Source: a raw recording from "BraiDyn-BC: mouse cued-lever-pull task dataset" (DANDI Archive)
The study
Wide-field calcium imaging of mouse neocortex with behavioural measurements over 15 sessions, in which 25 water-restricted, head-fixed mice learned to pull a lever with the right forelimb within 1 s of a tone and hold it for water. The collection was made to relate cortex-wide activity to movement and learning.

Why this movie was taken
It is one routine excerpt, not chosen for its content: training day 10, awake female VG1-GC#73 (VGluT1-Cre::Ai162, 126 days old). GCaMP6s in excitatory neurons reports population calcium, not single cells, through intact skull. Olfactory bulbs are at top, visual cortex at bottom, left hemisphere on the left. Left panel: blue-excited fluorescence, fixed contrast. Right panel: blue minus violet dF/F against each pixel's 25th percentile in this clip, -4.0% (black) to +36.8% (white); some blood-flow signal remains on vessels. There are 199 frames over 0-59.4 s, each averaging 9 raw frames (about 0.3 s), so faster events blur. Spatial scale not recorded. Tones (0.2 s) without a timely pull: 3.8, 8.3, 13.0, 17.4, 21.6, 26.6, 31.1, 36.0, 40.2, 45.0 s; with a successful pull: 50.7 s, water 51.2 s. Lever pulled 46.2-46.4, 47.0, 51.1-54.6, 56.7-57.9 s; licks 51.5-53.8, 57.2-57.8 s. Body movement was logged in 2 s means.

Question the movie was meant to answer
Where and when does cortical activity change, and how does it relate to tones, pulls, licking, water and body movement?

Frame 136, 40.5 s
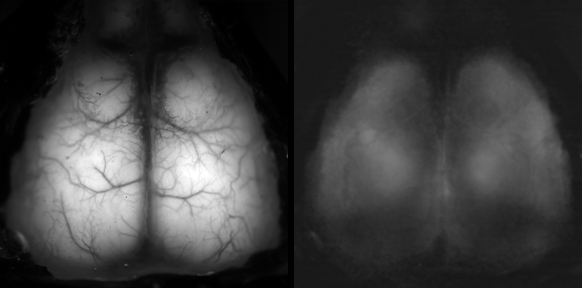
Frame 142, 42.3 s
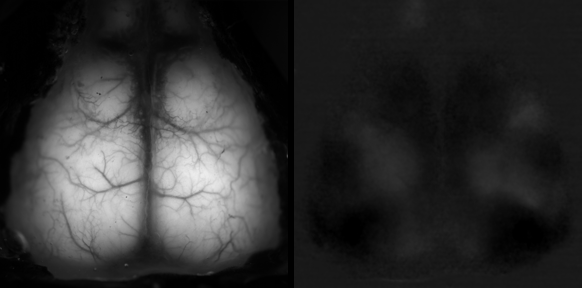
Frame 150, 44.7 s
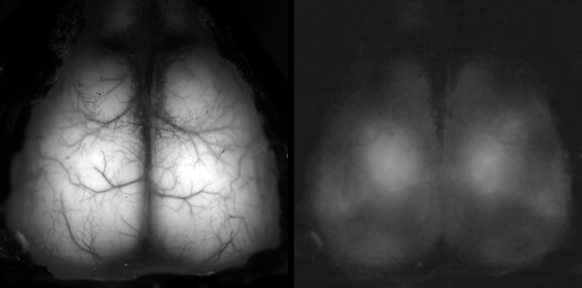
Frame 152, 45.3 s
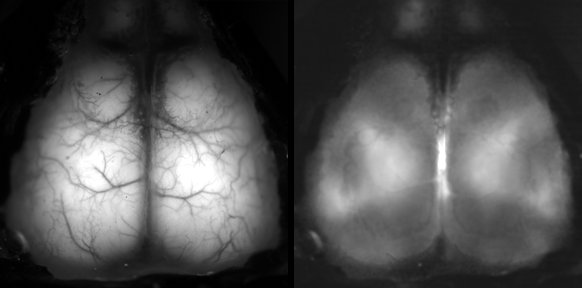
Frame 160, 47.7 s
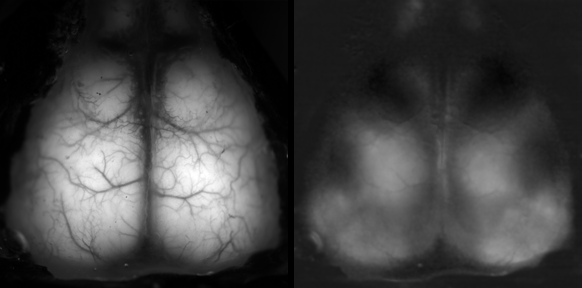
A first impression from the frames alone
Sinus brightening appears about 0.3 s after each of the last three tones and again at the uncued pull, as a possible vascular sign of pulling effort. Frames and notes: the sinus brightens weakly at 40.5 s (tone 40.2 s, miss), strongly at 45.3 s (tone 45.0 s, miss) and saturates at 51.0-51.3 s (tone 50.7 s, success). It saturates again at 56.7-57.6 s with an uncued pull. No comparable flash is described or shown after earlier tones. The summary treats these flashes as blood contamination and does not note their order relative to the tones. Established: less blood absorption brightens a vessel, and trunk or abdominal contraction can alter venous and intracranial pressure. Inference: the sinus may be emptied or compressed when the mouse braces. If so, the misses at 40 and 45 s were attempted pulls that were too weak or too late, and engagement was returning before the lever showed it. The left forelimb bias near 41 s fits this. There was also a flash at release (54.9 s), so it may mark any exertion.

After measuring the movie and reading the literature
Midline brain vein pales during pull-and-lick bouts
In three mice, the large vein along the brain's midline briefly looked paler in 16 events, 15 of them close to a lever pull or licking and only 1 after any of 40 missed tones, so it goes with active movement bouts and is no proof of hidden attempts to answer the tone.

The test that would decide the proposed meaning, aligning the sinus with continuous lever and full-rate load data, could not be run because those data were not supplied. What follows uses 0.3 s averages.

The superior sagittal sinus is normally a dark stripe because blood absorbs the imaging light. In the last 20 s of this movie it briefly pales. Against flanking cortex, raw blue rises 5.7% after the 40.2 s tone, 35% after 45.0 s and 45% after 50.7 s, and about 43% at the uncued 56.7 s pull. Earlier tones gave at most 3.1%; the quiet maximum is 4.1%. The observation holds, though 40.5 s is one weak frame.

Across six movies I counted 16 flashes above 10%, in three mice: 15 of 16 near a pull or lick, 8 of 16 soon after a tone, and only 1 of 40 missed tones followed by one. Two movies, one inactive session of the same mouse and one resting mouse, had none.

The change is most likely vascular. The blue rise peaks in the dark vessel, in-plane shifts are far too small, and reconstructed violet rises with blue. This reconstruction has a limit: the right panel damps dim pixels, so violet may be overestimated. Tissue of similar blue brightness showed little damping (right/blue slope 0.92-1.05) while the sinus gave 0.38-0.70, which favours a true violet rise without proving its size. Averaging nine raw frames blurs timing by up to 0.3 s and one-minute excerpts limit the counts; neither would by itself create a flash in one vessel.

Several results go against an effort reading. Only 14 of 34 pulls flashed: 13 of 15 with licking, 1 of 19 without. Eleven of 24 high-load bins had none, and load correlates with the sinus even in the flash-free resting movie. Exertion, licking and reward seeking are therefore not separated. Limb cortex rose 0.6 s before the 45.0 s tone, so that bout was under way already; pulls at 46.2 and 47.0 s lacked a large flash. The stripe did not narrow, so emptying or compression is inference.

The source passages treat haemodynamics as a nuisance and describe no sinus response. The nearest paper opened, PMC11931294, reports fast haemoglobin loss in large draining and meningeal veins at locomotion onset; dural constriction (PMC4181491) and suspected sinus contamination of midline signals (PMC12119086) are also known. What is left is a case in the sinus itself during pull-and-lick bouts, surviving violet subtraction: a caution for midline analyses.

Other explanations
1. Licking, jaw or reward-seeking rather than limb effort. For: 13/15 pulls with licks flash, 1/19 without; other6 flashes with licks and no pull. Against: 45.3, 40.5 and 54.9 s in main had no licks within 0.9 s; main flashes at 51.0 and 56.7 s began about 0.5 s before first lick; flash fades while licking continues (52.5-53.8 s). Cannot be separated from whole-body vigour; about 30% as the chief driver, within the vascular account.
2. Tone-evoked vascular or startle response. For: 8 of 16 flashes follow tones. Against: 1 of 40 missed tones flashed above 10%; 8 of 16 flashes had no preceding tone. About 3%.
3. Motion artefact. For: coincides with movement. Against: shifts of 0.08 px or less in flash frames checked, whole-sinus pattern. Out-of-plane motion not excluded. About 7%.
4. Calcium from midline cortex, or a processing effect of damping. For: neighbouring cortex rises; dim pixels damped, so violet is overestimated where damping acts, possibly set by violet brightness which I cannot see. Against: raw blue peaks in the dark vessel itself above both flanks, and equally bright off-midline tissue has slope 0.92-1.05 against 0.38-0.70 in the sinus. About 7%; a small calcium share may add.
5. Failed cued pull (first reader's). For: weak flash at 40.5 s and limb cortex rising after that tone. Against: 45.3 s episode began before its tone; 1/40 missed tones; short real pulls usually lack a flash. See probabilities above.

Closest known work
Nearest opened: PMC11931294 (by passages; Eyre et al. 2025): locomotion causes a fast early HbT drop and apparent constriction in large veins draining to the sagittal sinus and in meningeal veins of head-fixed mice, not scaling with event size. Same: fast loss of venous blood signal at movement onset, weak scaling. Differs: treadmill, veins beside the sinus, multi-wavelength reflectance with measured HbT. Left as new here: the sinus itself, pull-and-lick bouts, and a large residue after violet subtraction in GCaMP imaging (3 mice).
PMC4181491 (opened; Gao & Drew abstract): most dural vessels constrict about 11% during locomotion. Differs: single vessels over somatosensory cortex.
PMC12119086 (by passages): GFP brightens at locomotion onset through haemodynamic occlusion; authors suspect the superior sagittal sinus contributes in ACC. Differs: two-photon, no direct sinus trace in the passages read.
PMC4764666 (Gao & Drew 2016): not in the open collection; known only through PMC11931294, which says ICP rises with, and just before, locomotion.
Garborg et al. 2025 preprint: not found, title seen only in the PMC11931294 reference list.

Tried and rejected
Tone-evoked flash: 1 of 40 missed tones. In-plane motion: too small (a first registration in a check failed and was redone). Display saturation: raw blue shows the flash. Simple proportionality to load or pulling: 11/24 high-load bins and 20/34 pulls without a flash; load correlation also in flash-free other5. Narrowing of the sinus: looked for, not seen. Dim-pixel damping as the whole cause of the violet estimate: disfavoured by tissue of equal blue brightness, not excluded for violet-based damping. Left forelimb bias near 41 s: 21.2% left against 12.7% right, but this does not identify a right-paw attempt. Not run: continuous lever, full-rate load, raw violet, session-wide alignment; data not supplied. Literature searches; many hits unrelated.

